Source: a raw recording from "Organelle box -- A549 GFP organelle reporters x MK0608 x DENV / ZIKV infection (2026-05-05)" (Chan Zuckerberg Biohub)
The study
Live A549 human lung adenocarcinoma cells carrying one GFP organelle marker and one mCherry virus reporter are imaged with or without dengue or Zika virus, and with the antiviral MK-0608 (blocks viral genome replication) or its solvent DMSO.

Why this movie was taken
It is one of 16 fields of well D3, uninfected with 30 µM MK-0608, a drug-only control; uninfected DMSO well D2 is the vehicle comparison. Top left: GFP-G3BP1 (stress granule marker). Top right: label-free phase, one plane. Bottom left: mCherry pAL40, a DENV infection sensor; from general knowledge, such sensors are anchored in the endoplasmic reticulum and enter the nucleus when cut by viral protease. Bottom right: merge, GFP green, mCherry magenta. Spinning-disk confocal, four frames at 0, 6, 12 and 18 h after the first; 0.353 µm per pixel. GFP is a maximum projection that may not span the cells' depth. Fluorescence is reduced in size, with gamma 0.7 and fixed contrast; bright parts can saturate. Bleaching, drift and focus are uncorrected, and events between frames are unseen. Fields may overlap and are not independent replicates.

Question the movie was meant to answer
Without virus but with the drug, how do G3BP1 distribution, the sensor's location and the cells' appearance compare across 18 h?

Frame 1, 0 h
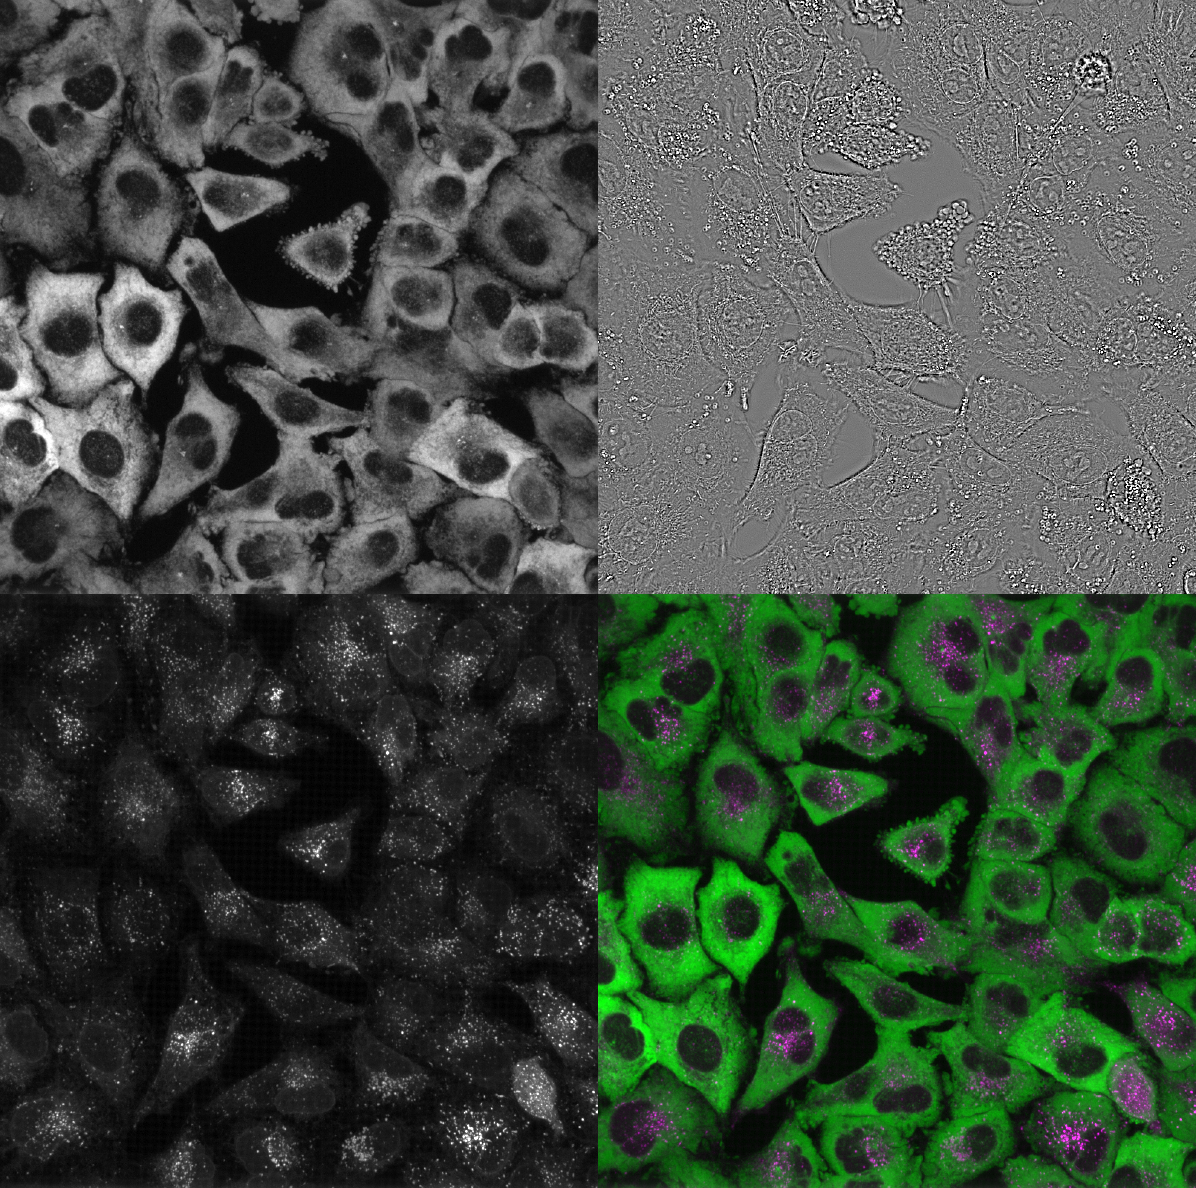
These A549 lung epithelial cells have no virus to fight, so the experiment asks whether MK-0608 alone disturbs them. The drug is a nucleoside analogue that, once phosphorylated by the cell, stops flaviviral RNA polymerase; with that target absent, any response would be an off-target effect or ordinary culture behaviour. G3BP1 is an RNA-binding protein, normally dispersed in the cytosol. When translation initiation stalls, it condenses with released mRNA into stress granules. The sensor should stay tethered to the ER unless viral protease frees it to enter nuclei, as in a related dengue reporter (PMC9640912).

At 0 h most cells look unstressed by this measure: G3BP1 fills the cytoplasm smoothly and is largely excluded from nuclei, with only a few tiny bright specks in some cells, too sparse to call a stress granule response. Its level varies between neighbours, probably reflecting expression. The sensor gives a faint cytoplasmic haze plus many puncta, often clustered beside the nucleus; these are possibly lysosomes, where mCherry resists acid and proteases and can accumulate (PMC10085801). Nuclei are mostly dim, as expected without protease, although one compact cell, granular in phase, is bright throughout.

The layer is nearly confluent, with one large gap and several smaller ones leaving about 7% of the field open. Several cells bordering or within the large gap bear surface blebs, and phase shows a rounded cell elsewhere, so some cells are already contracting or unhealthy; one frame cannot assign this to the drug.

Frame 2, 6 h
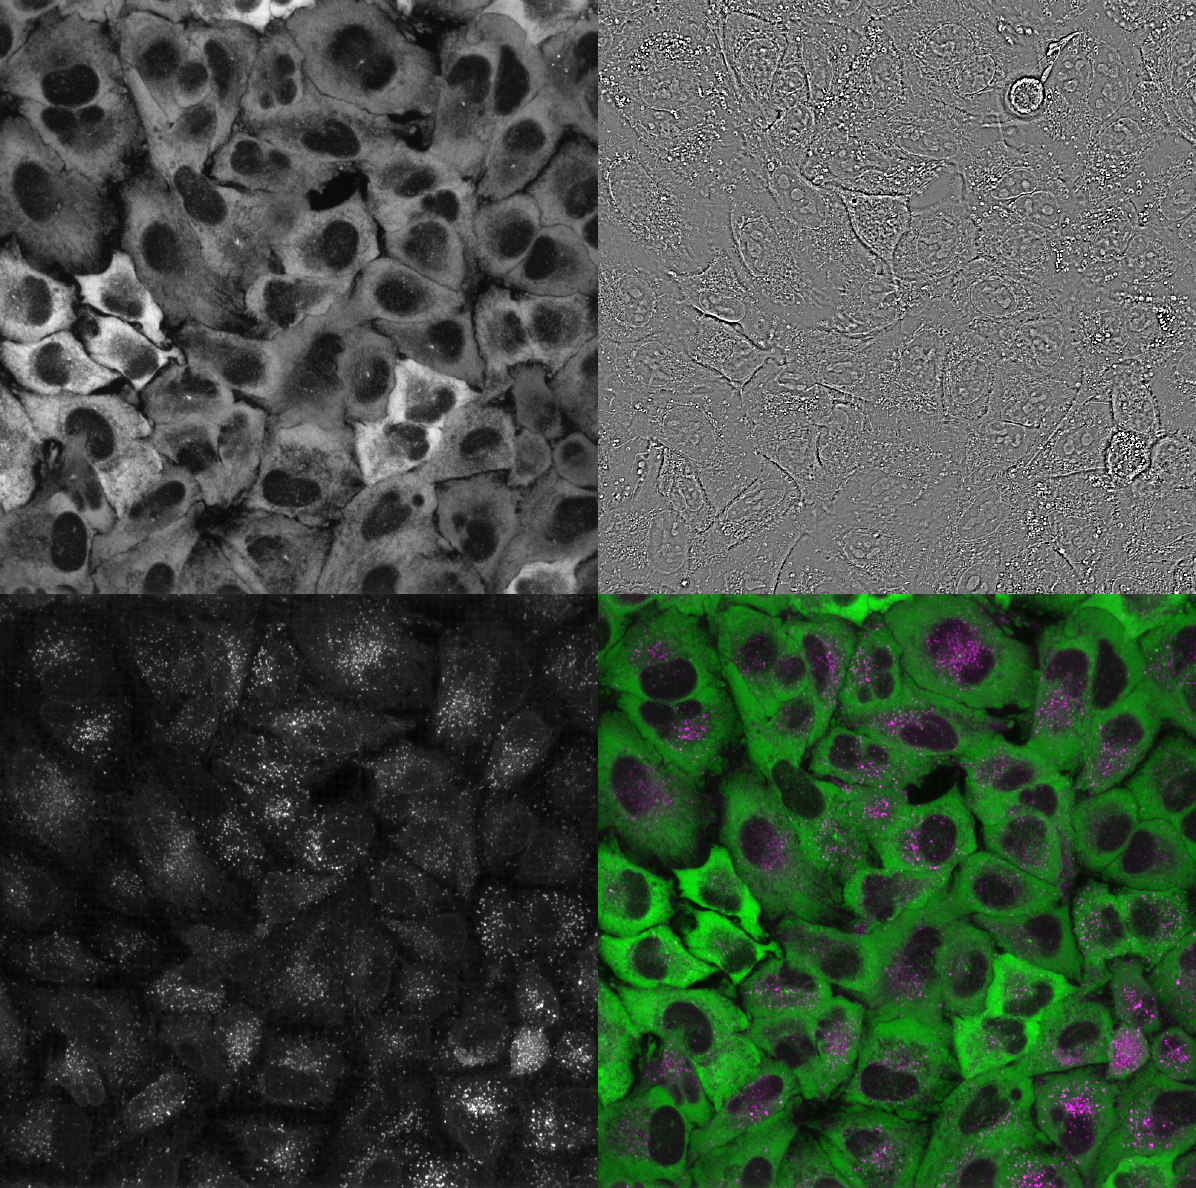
The monolayer has nearly healed its gaps: cells spread and probably crawled into the open space, helped by division, cutting the open area from about 7% to 0.3% of the field, mostly one small hole. The blebbed cells are gone from the margin, replaced by flat, spread ones. Individual paths are lost over 6 h, but this weakens my earlier suggestion that they were unhealthy; blebbing may have been transient cortical contraction, for instance after division.

Two neighbouring cells with high G3BP1 appear to have become four smaller ones, and another is replaced by an adjacent pair. Daughters inheriting the parent's expression level would explain this, so the drug is probably not blocking proliferation, though no mitosis was caught.

G3BP1 remains dispersed with rare specks, giving no sign of widespread stress granule assembly. Its typical level is unchanged; only the brightest cells are slightly dimmer, perhaps because they have spread or bleached. The sensor stays punctate around dim nuclei, and the compact bright cell persists, still granular in phase. The small rounded cell also remains in phase but has no G3BP1 or sensor signal of its own, so it is probably dead or detached and lying on the layer.

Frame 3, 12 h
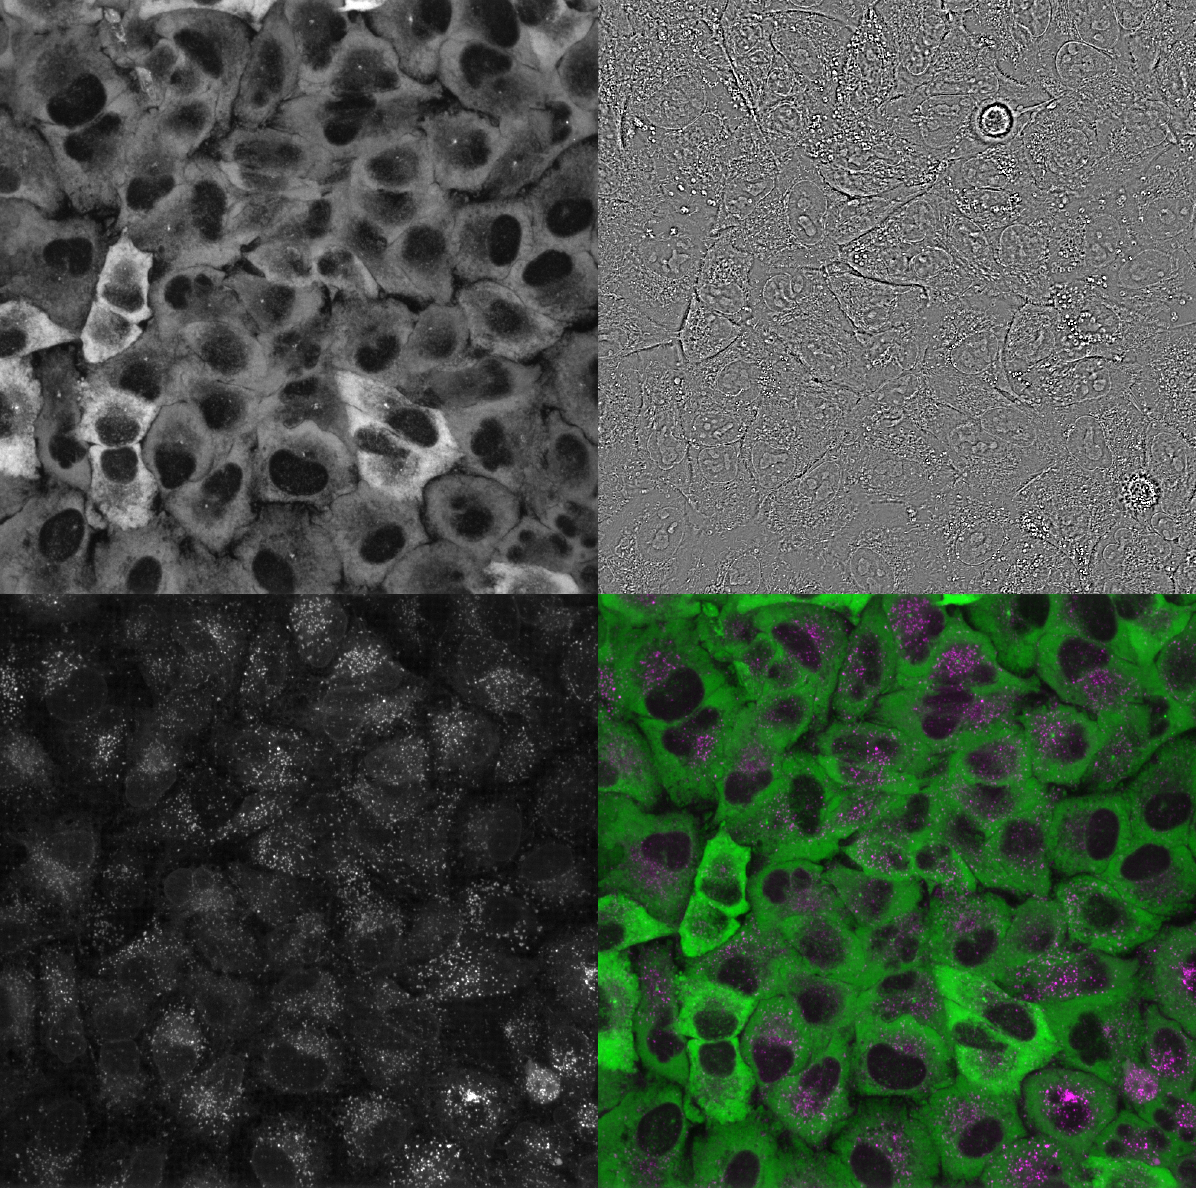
The monolayer has now sealed the remaining hole and keeps packing in cells, so 30 µM MK-0608 still shows no obvious toxicity. Where one large cell with strong G3BP1 lay, two similarly bright cells now meet at a straight shared border with their nuclei beside it. They are probably daughters, though no mitosis was caught. The bright pair farther across the layer has spread and stayed together. Other bright cells have rearranged, so motility persists at confluence.

G3BP1 remains smooth in the cytoplasm and low in nuclei, with the same rare specks, arguing against sustained stress granule assembly but not against brief episodes between frames.

The sensor remains punctate around dim nuclei. One cell has carried a dense cluster of bright puncta beside its nucleus since 0 h, and that cluster is now tighter and partly merged, perhaps lysosomes gathering near the centrosome. The compact sensor-bright cell is rounder and remains granular in phase, and its G3BP1 no longer stands out from the cells around it. Its whole-cell sensor signal, several times the field's typical level in every frame so far, could mean high expression in a thick, compact cell or a slowly dying one; with no viral protease present, cleavage is unlikely. The other rounded cell still lies on the layer without its own fluorescence. Two such cells are too few to implicate the drug.

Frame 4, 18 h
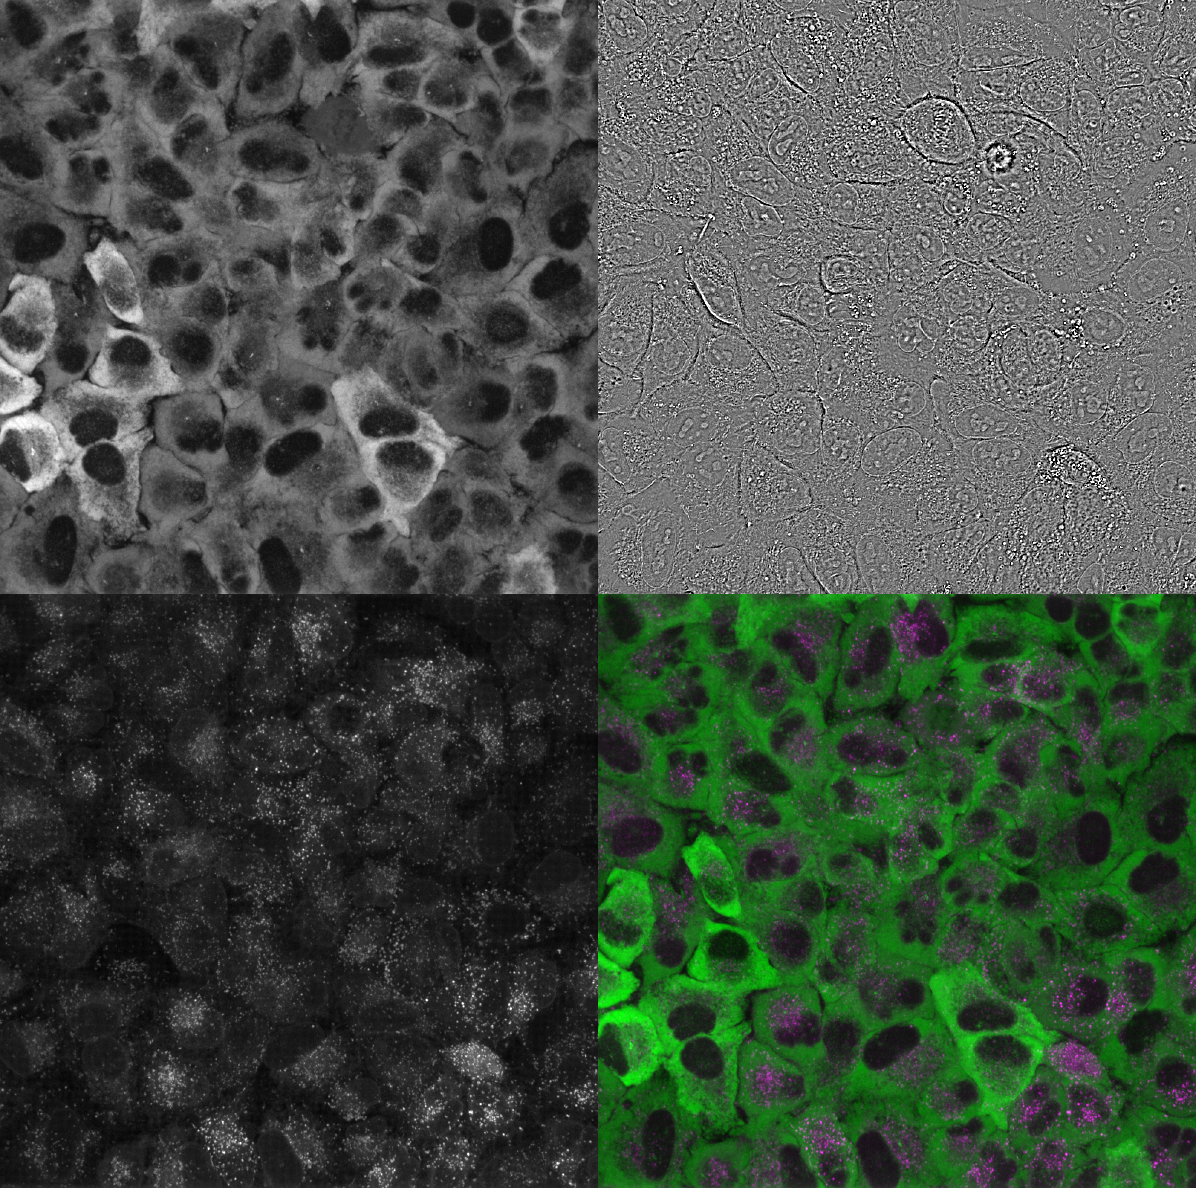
The monolayer is still proliferating after at least 18 h in this drug: an oval, sharply outlined cell beside the persistent rounded one has no dark nucleus, and phase shows a textured band across its middle like a metaphase plate. Its G3BP1 is even throughout and dimmer than in its neighbours, as expected when nuclear envelope breakdown lets the protein mix through the cell, and sensor signal is cleared from the centre, where the spindle and chromosomes would lie. This is very likely mitosis and stronger evidence for division than the sibling pairs alone. One high-G3BP1 pair has parted into a spindle-shaped and a triangular cell while two others stay joined, so neighbours still move within the crowded layer. By eye, nuclei have risen from about 55 at 0 h to about 90, while the covered area grew by less than a tenth, so division, perhaps with some inward migration, has packed the layer. Many nuclei look lobed, as some did earlier; vehicle-treated fields show the same shapes, so the drug is not needed to explain them.

G3BP1 shows no widespread stress granules, and the sensor stays punctate around mostly dim nuclei. The cell with the bright perinuclear cluster is gone, and two smaller cells with perinuclear puncta lie in its place, so it may have divided and shared them out. The sensor-bright, granular cell is now wedge-shaped, about 24 µm from its previous position. It is the only such cell in each frame, so it is probably the same one, flattened again, which argues that it is alive.

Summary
Without virus, MK-0608 has no viral polymerase to stop and the sensor has no viral protease to cut it, so this field reports how A549 cells live with the drug. At 0 h one large gap and several smaller ones leave about 7% of the field open, and several blebbed cells lie in or beside the largest. By 6 h flat cells have nearly filled the gaps (0.3% open), and by 12 h the layer is sealed, probably through spreading, crawling and division. Pairs with matching high G3BP1 at 6 and 12 h suggest daughters. At 18 h one cell with an apparent metaphase plate and no dark nucleus is very likely in mitosis, and the count of nuclei by eye has risen from about 55 to about 90. G3BP1 stays dispersed in the cytoplasm and low in nuclei, with rare specks, so translation was probably not widely stalled at the sampled times. Sensor puncta persist, often beside the nucleus, possibly in lysosomes. A rounded cell without fluorescence and one sensor-bright cell are present throughout, but rounding never spreads through the layer.

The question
Largely answered at this time resolution. All four frames show dispersed cytoplasmic G3BP1 without widespread granules, and a punctate sensor around mostly dim nuclei, with one compact or wedge-shaped cell as the bright exception. The cells change more than either marker does: the gaps close between 0 and 12 h, and crowding continues to 18 h. Three fields of vehicle well D2 look alike in kind: G3BP1 is dispersed with similar rare specks, the sensor is punctate, and gaps fill (26 to 44% open at 0 h, 0 to 4% at 18 h), while the fields examined closely show surface blebs, mitotic-looking cells and lobed nuclei. This argues against strong toxicity or a block to proliferation. It cannot exclude modestly slower growth, because the fields start at different densities and each condition has one well. Typical G3BP1 level drops only about 5% over 18 h, mostly in the brightest cells, while mean sensor signal rises by about a quarter, partly because more of the field is covered; bleaching, focus and cell thickness also contribute. Granules lasting less than 6 h could be missed.

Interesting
1. Several nuclei are lobed or appear as clustered parts, already at 0 h and in many cells at 18 h. Vehicle-treated cells show the same, so ordinary A549 nuclear instability, faulty chromosome segregation or overlapping cells is more likely than a drug effect. I am fairly sure of the shapes, unsure of the cause and of any difference in frequency. DNA and lamin staining, scored blind in D2 and D3, would test it.

2. High G3BP1 persists in local groups and matched pairs, suggesting that daughters inherit expression level. Confidence is moderate, because divisions were not followed. Imaging every 10 minutes with lineage tracking would test this, and arsenite could show whether high expressers form granules more readily.

3. One sensor-bright cell, several times above the field's typical level, is compact at 0 and 6 h, rounder at 12 h and wedge-shaped at 18 h. It is the only such cell in every frame, so it is probably one motile, living cell with high expression, though a stressed cell remains possible. Frequent imaging with a viability dye would separate these, and a lysosome dye would test where the puncta reside. In another cell a dense perinuclear cluster of puncta lasts from 0 to 12 h, then two smaller cells with puncta take its place, perhaps daughters sharing the cluster.

